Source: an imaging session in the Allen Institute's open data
# The mouse sat still, and its visual cortex held the picture

This session was built to surprise a running mouse. A wheel drove a pattern of stripes across a screen, and now and then the link was broken. But the mouse did not run. It rocked and shuffled, and for 26 minutes the stripes only crept and paused in front of it.

Visual neurons are expected to tire quickly of an unchanging image. Many of these did not, even when it rested for 20 seconds. About a quarter of the neurons in primary visual cortex (V1) kept reporting where the stripes lay on the retina, together fixing their position to better than a degree. At one depth their signal more than doubled over eight seconds of looking at the same thing. That standing activity also shaped how the cells took the planned surprises.

## The circuit and the experiment

V1 receives the retinal image through the thalamus and passes it to higher areas, including the neighbouring lateromedial area (LM). Both areas also receive signals about movement and arousal. One influential view holds that they use these signals to predict visual motion and to flag errors.

The recording followed 2,159 neurons for 72 minutes in one male mouse, 102 days old, in a session labelled the first of its series. There were 1,191 cells in V1 and 968 in LM, in four planes per area at about 60, 200, 325 and 410 µm deep. Each was imaged 9.5 times a second. The calcium sensor, jGCaMP8s, was targeted to cell bodies and expressed in excitatory and inhibitory neurons alike, so the two cannot be told apart. Layers were not verified. Response sizes below are percentage changes in fluorescence.

The wheel-driven stripes were vertical and repeated every 25°. They were interrupted for 0.35 s by a halt, a grey blank, or drifting stripes rotated by 45° or 90°, 35 times each. The mouse also saw flashed gratings, a replay of prerecorded fast stripe motion, a noise film and small patches for mapping receptive fields.

The mouse sustained a forward speed above 5 cm/s for under two seconds in the whole session. The stripes crept at a median of 0.6° per second, about a hundredth of their speed in the replay. Fidgets and eye movements still shifted them often: at a typical moment, the retinal image had stayed within 2.5° for about three seconds. The cortex was otherwise ordinary. Activity rose within about 0.15 s of a flash, 58% of cells distinguished grating directions, and 86% responded repeatably to the film.

## A standing map of the stripes

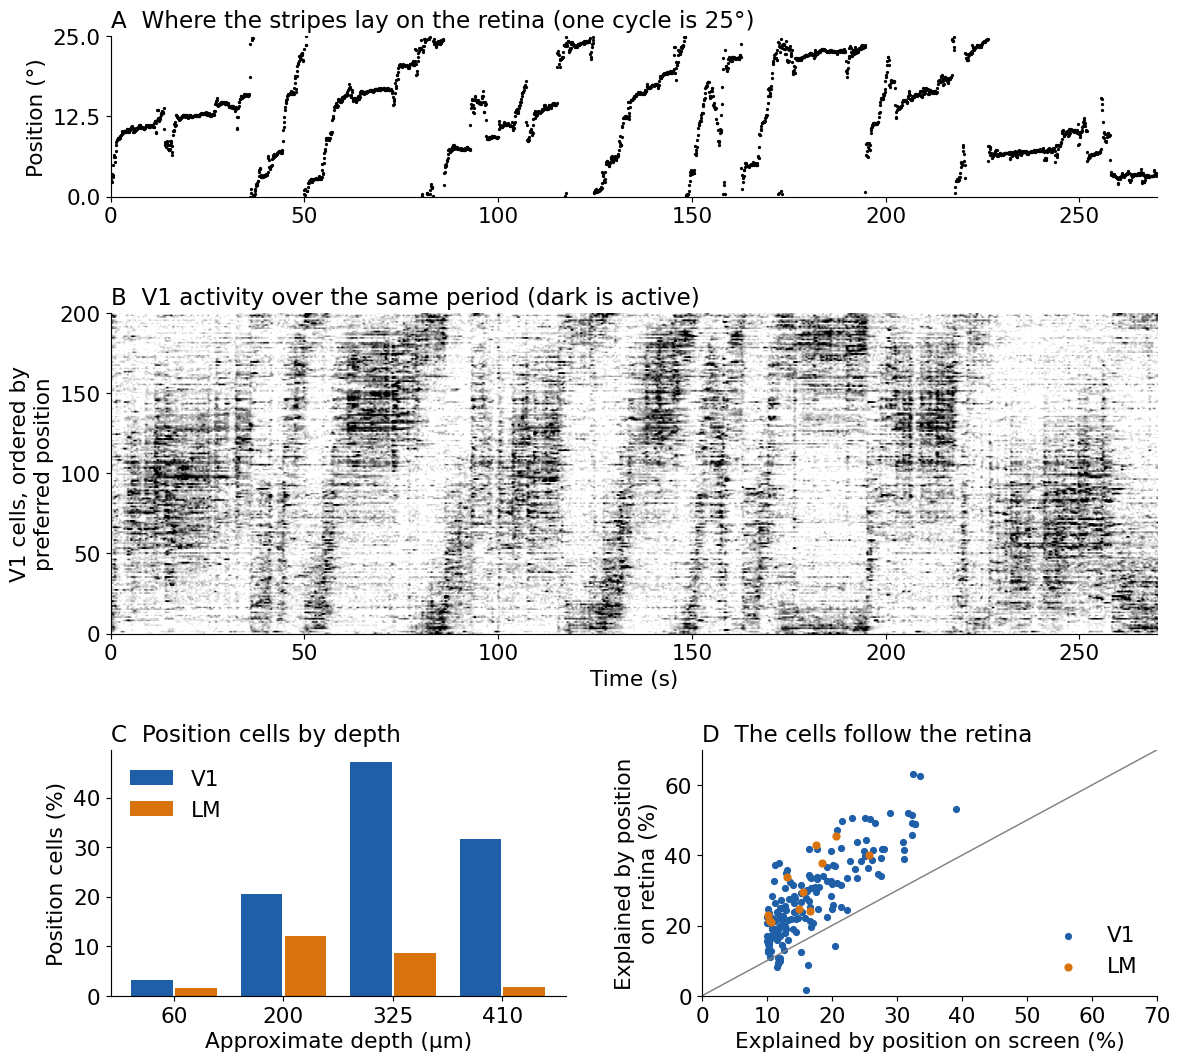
**V1 cells divide the possible stripe positions among themselves.** As the stripes crept, activity passed from one set of cells to the next. When the stripes rested, it stayed with one set (panels A and B, with cells ordered by their preferences at other times).

Call a neuron a position cell if stripe position on the retina predicts more than a tenth of its activity variance in held-out periods. By that standard 27% of V1 cells and 7% of LM cells qualified, and none did when the stripe record was shifted in time. The typical position cell was active over about 9° of the 25° cycle and had a single peak. Preferences covered the whole cycle, and cells 20 to 50 µm apart were about as different as distant ones.

Depth mattered greatly (panel C). From the shallowest V1 plane to the deepest, position cells made up 3%, 21%, 47% and 32% of neurons. In LM they made up 2%, 12%, 9% and 2%. The shallow cells were not blind, since most responded repeatably to the film. They largely ignored where a still pattern lay.

The V1 population specified stripe position in held-out half-second samples with a median error of 0.74°, against about 6° by chance. LM did almost as well, at 0.80°, so its many weakly tuned cells evidently add up. Pupil size, fidgeting, gaze and slow drift together explained only about 1% of a position cell's variance. Its modulation was about eleven times that of the surrounding tissue.

The likely mechanism is the classical simple-cell receptive field, with adjacent zones that prefer light and dark. Such a cell is driven when the stripes line up with its zones and suppressed half a cycle away. Simple cells are known to be common in the layer where thalamic input arrives. That might explain the peak at middle depth, although the small, densely packed cells typical of that layer were most evident one plane higher.

**The map belongs to the retina in both areas.** The mouse made 153 saccades, or quick gaze shifts, during these 26 minutes. Judged by the cells' own responses, saccades moved the image by about 5°, enough to hand it to different cells. Among 171 cells that tracked position on the screen, 94% were better described once gaze was included. Their median explained variance rose from 15% to 27% (panel D). V1 and LM needed nearly the same allowance for gaze, so LM showed no sign of stabilising the scene against eye movements.

An independent test agrees. Earlier in the session, a stationary grating had been flashed 34 times in one place. The V1 map shifted from flash to flash with the direction of gaze (correlation 0.88) and placed the retinal image to within a median of about 0.6°. Part of what looks like trial-to-trial noise in these cells is an accurate report of where the eye was pointing.

## A signal that grows where it might have faded

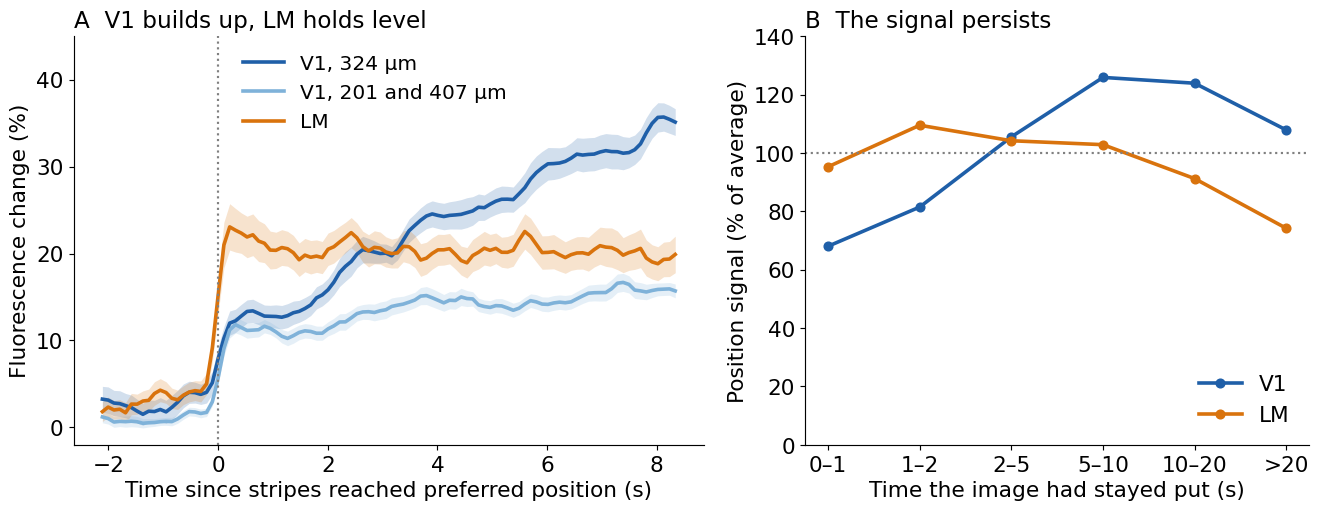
**Position cells in the middle of V1 build up over seconds.** When a saccade or a nudge of the wheel brought the stripes to a cell's preferred position, the cell responded at once. What followed depended on where the cell was (panel A; shading shows standard errors). LM held level on average, with a response at 6 to 8 s that was 0.9 times the response in the first second or so, though most of its cells at 201 µm rose modestly. V1 cells at 201 and 407 µm grew by a factor of 1.4. V1 cells at 324 µm grew by a factor of 2.9 (95% interval 2.4 to 3.5), and 127 of those 155 cells rose.

The image lined up only slightly better during the climb, and after saccades, when it did not improve at all, the signal still doubled. The growth appeared in dim and bright cells, in both halves of the period, and whether or not the pupil was constricting. Nor was it recovery from a general suppression after saccades, because cells whose stripes stayed in range across a saccade showed no immediate drop.

The same cells were slow to let go. After a saccade took their stripes away, their signal needed nearly a second to halve, about twice as long as in LM. At two to three seconds they kept about a fifth of it, while LM cells had returned to baseline. The middle of V1 therefore carried the present image together with a fading trace of the previous one.

One possible cause is recurrent excitation among similarly tuned cells, or inhibition that slowly weakens. Another is calcium accumulating during sustained firing, with little change in firing itself. Brief calcium transients halved in about 0.2 s here, as they did in the other planes compared, which argues against a merely sluggish sensor. Estimated firing roughly doubled, but it is derived from the same fluorescence, so only electrical recording could settle the matter.

Either way, the map endured (panel B). After the image had stayed within 2.5° for more than 20 s, the V1 signal was past its peak but stood at 108% of its average strength, and the LM signal at 74%. Only six episodes lasted that long, and small jitters may have kept refreshing the retina. Over the full 26 minutes, the V1 signal went from 98% of average in the first fifth to 100% in the last.

One result points the other way. V1 cells that preferred vertical flashed gratings responded 34% less after the long exposure than before it, while those preferring horizontal ones responded 30% more. LM changed little. This could be lasting adaptation. However, the pupil was wider the second time, and the flashed stripes appear to have started from a different position, which matters greatly to these cells.

## What the surprises did

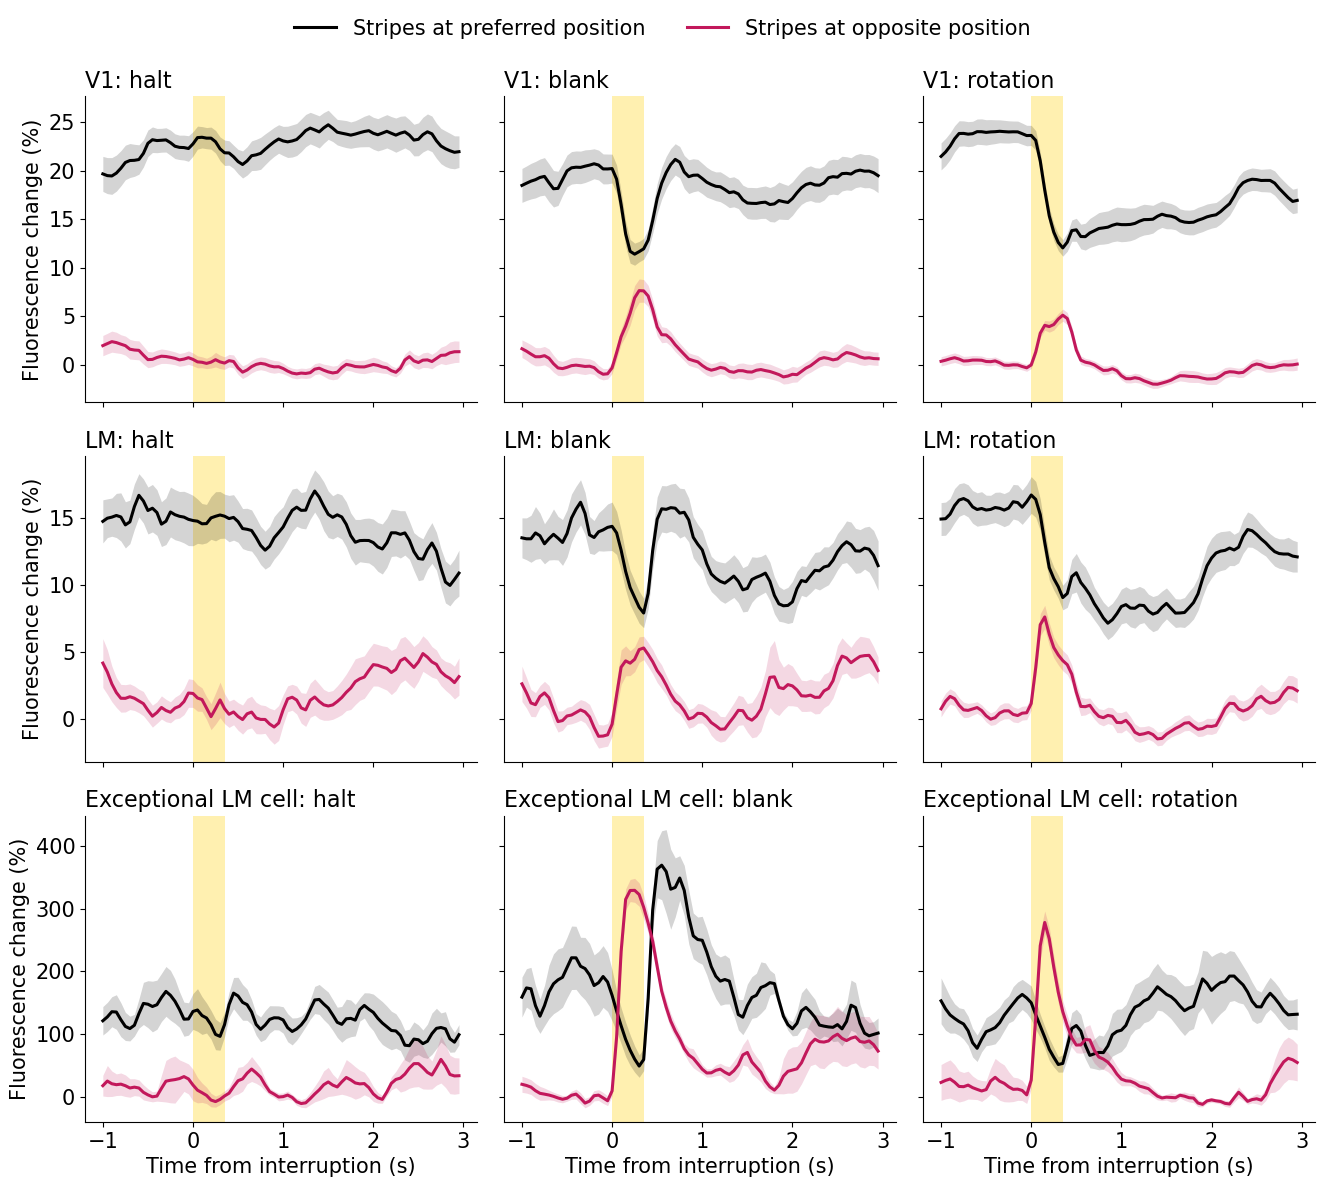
The figure follows position cells through each kind of interruption, marked in yellow. Black shows cells that the stripes were driving, and magenta shows cells that preferred the opposite position. One exceptionally strong LM cell has the bottom row to itself and is left out of the LM averages here.

**A halt matters only when there is motion to stop.** Halts of the wheel-driven stripes excited 1.2% of all cells, where chance would give 1%. This says nothing against prediction errors, because a sitting mouse should expect no motion and almost none was removed.

During the fast replay, halts excited 9% of cells, although the mouse had no control over the stripes and was not running. Among position cells, the response depended on where the stripes stopped. Cells that preferred the stopping place rose by 6%, and cells that preferred the opposite place fell by 4%. V1 activity identified the stopping place to within 3° on all eight halts.

Eight trials are few, and position cells were a minority of the responders. Still, some halt responses are evidently responses to a newly stationary picture. This agrees with Muzzu and Saleem (2021), who found that ordinary visual selectivity can produce signals resembling mismatch responses.

**A blank fades the map, and in one LM cell reverses it.** Blanks excited 20% of all cells, and 13% responded before the stripes returned. Among position cells, the driven ones fell and the silent ones rose. In V1 the driven cells dropped from 20% to 12%. Cells preferring the opposite position rose from zero to 7%, not reliably above their level of 5% on a steady grey screen. LM was similar, with driven cells falling from 14% to 9% and opposite cells rising to 5%. That exceeded their grey-screen average of 2%, but only about half of the cells passed their own grey level. Release from suppression could explain much of the rise in both areas.

The exceptional LM cell went much further. When the stripes had lain opposite to its preferred position, a blank drove it from silence to about 300%, more than its preferred stripes did when at rest. Rotations, which also remove the vertical stripes, gave a similar burst. This resembles a negative afterimage. Where a dark bar has rested, grey is a brightening, and where a light bar has rested, it is a dimming. Adaptation as early as the retina would be enough to produce it. Hardly any other position cell reversed reliably.

Most cells that responded to blanks were not position cells, and as a group they responded nearly as strongly to blanks in the fast replay. They probably signal the loss of contrast itself.

**A rotation suppresses the map for longer than it lasts.** The 45° rotation excited 15% of cells and the 90° rotation 31%. Which cells responded was fairly predictable from their responses to the same gratings in a random sequence (correlations of 0.70 and 0.68). Cells selected for the 45° grating responded no more when it was a rare interruption, at 18% against 19%. Cells selected for the 90° grating responded 1.8 times as strongly. That excess could reflect surprise, or simply a long rest from anything like their preferred orientation.

The less expected effect came afterwards. About a second after a rotation began, with the original stripes back on screen, the driven position cells were at only 62% of their earlier level in V1 and 51% in LM. V1 cells were still down on 55 of 70 rotations, and recovery took two seconds or more. After an equally long blank, the two areas were back to 93% and 82%.

A competing image therefore set the map back further than simply removing the image did. The rotated stripes also drifted fast, so their motion may matter as much as their angle. A plausible guess is that the cells they excite recruit inhibition that outlasts them, or that disrupts whatever sustains the slow build-up.

## Eyes, arousal and the shallowest cells

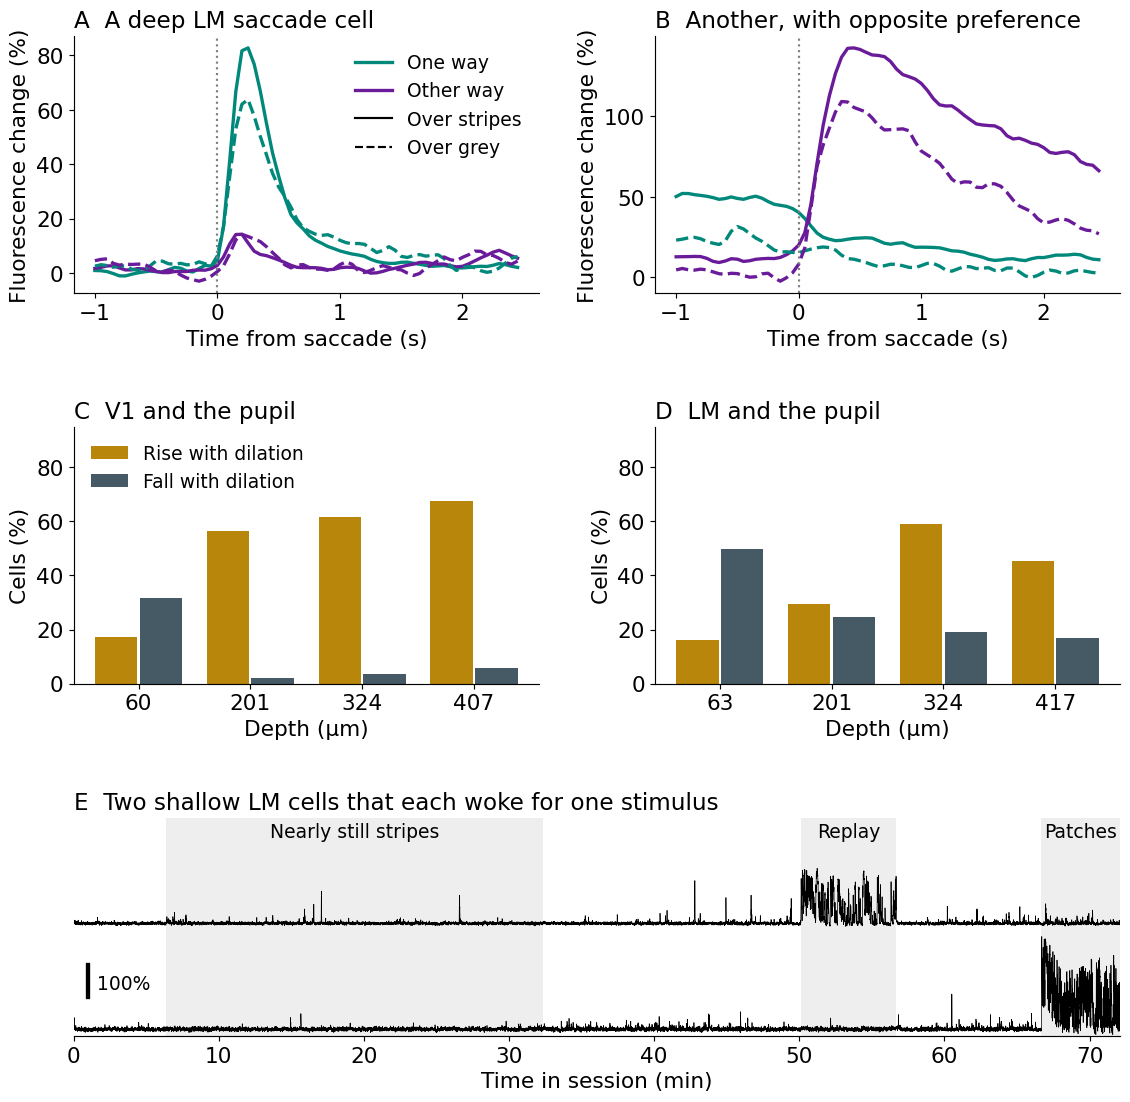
**Deep LM reports which way the eye has jumped.** The deepest LM plane had almost no position cells, but it held the session's clearest eye-movement cells. Of the 62 neurons that most sharply separated the two directions of saccade, 20 lay in this plane, which contained only a tenth of all cells.

One gave a brief burst on 87% of saccades in one direction and 11% in the other (panel A). It responded to just 3% of body fidgets that lacked a saccade. Another responded to 89% of saccades in the opposite direction and stayed active for more than two seconds (panel B).

These responses did not need stripes sweeping across the retina. The pattern that this plane showed over stripes also gave the direction of 43 of 48 saccades made in the grey gaps between flashes or over the mostly grey screen of patch mapping. The other planes scored 68% to 80%. Screen edges remained visible, so a visual contribution is not excluded.

Miura and Scanziani (2022) showed that V1 receives a non-visual, direction-specific saccade signal from the pulvinar nucleus of the thalamus. King and colleagues (2023) found that, among excitatory cells, saccade responses are commoner in deep layers. A similar input may reach these LM cells. LM thus held both the retinal position of the image and the direction of the eye's last jump, mostly at different depths.

**The shallowest cells go their own way, most clearly in LM.** Over the whole session, 57% to 67% of cells in the three deeper V1 planes were more active when the pupil was wide, and fewer than a tenth were less active. Near the surface the balance reversed (panels C and D). In the top V1 plane 32% were less active and 17% more active. In the top LM plane the figures were 50% and 16%.

These correlations were weak, with medians between −0.07 and 0.14 across planes. The reversal was present in uncorrected fluorescence, so background subtraction did not create it, but it vanished during the film. In V1 it was fragile. It was unclear in estimated firing and during the wheel-driven stripes, and two-thirds of the top cells there rose while the pupil was in the act of widening. Allowing for fidgeting roughly halved the LM effect. Arousal-linked inhibition of superficial cells is one explanation, and small movements of the brain remain a rival. The stripe map itself hardly depended on arousal: V1's error stayed between 0.7° and 0.8° from the smallest pupils to the largest.

Two cells in the top LM plane show how misleading silence can be (panel E). One was strongly active for 42% of the fast replay and 0.2% of the remaining time, even though brief flashes of similar moving stripes left it quiet. It may need motion that continues for longer than a flash. The other was strongly active for 0.1% of the first 67 minutes. Within a second of the first small patch it switched on, and it was active for 59% of the final five minutes, favouring the lower part of the screen. Powerful suppression by large patterns would explain this, although the patches were also finer and flickered faster.

## What this adds up to

In this one mouse, a nearly still scene was represented continuously, most strongly in the middle of V1. The representation moved with the eye, strengthened over seconds, largely bounced back from a blank and was set back by a rival pattern. LM carried the same information with fewer strongly tuned cells and little build-up.

Whether the build-up reflects spikes or calcium, and whether it occurs in other mice, remains open. The session cannot say how cortex treats a broken prediction during running. It does show that a cell's response to an interruption can depend on exactly where the stripes and the eye were when it came.

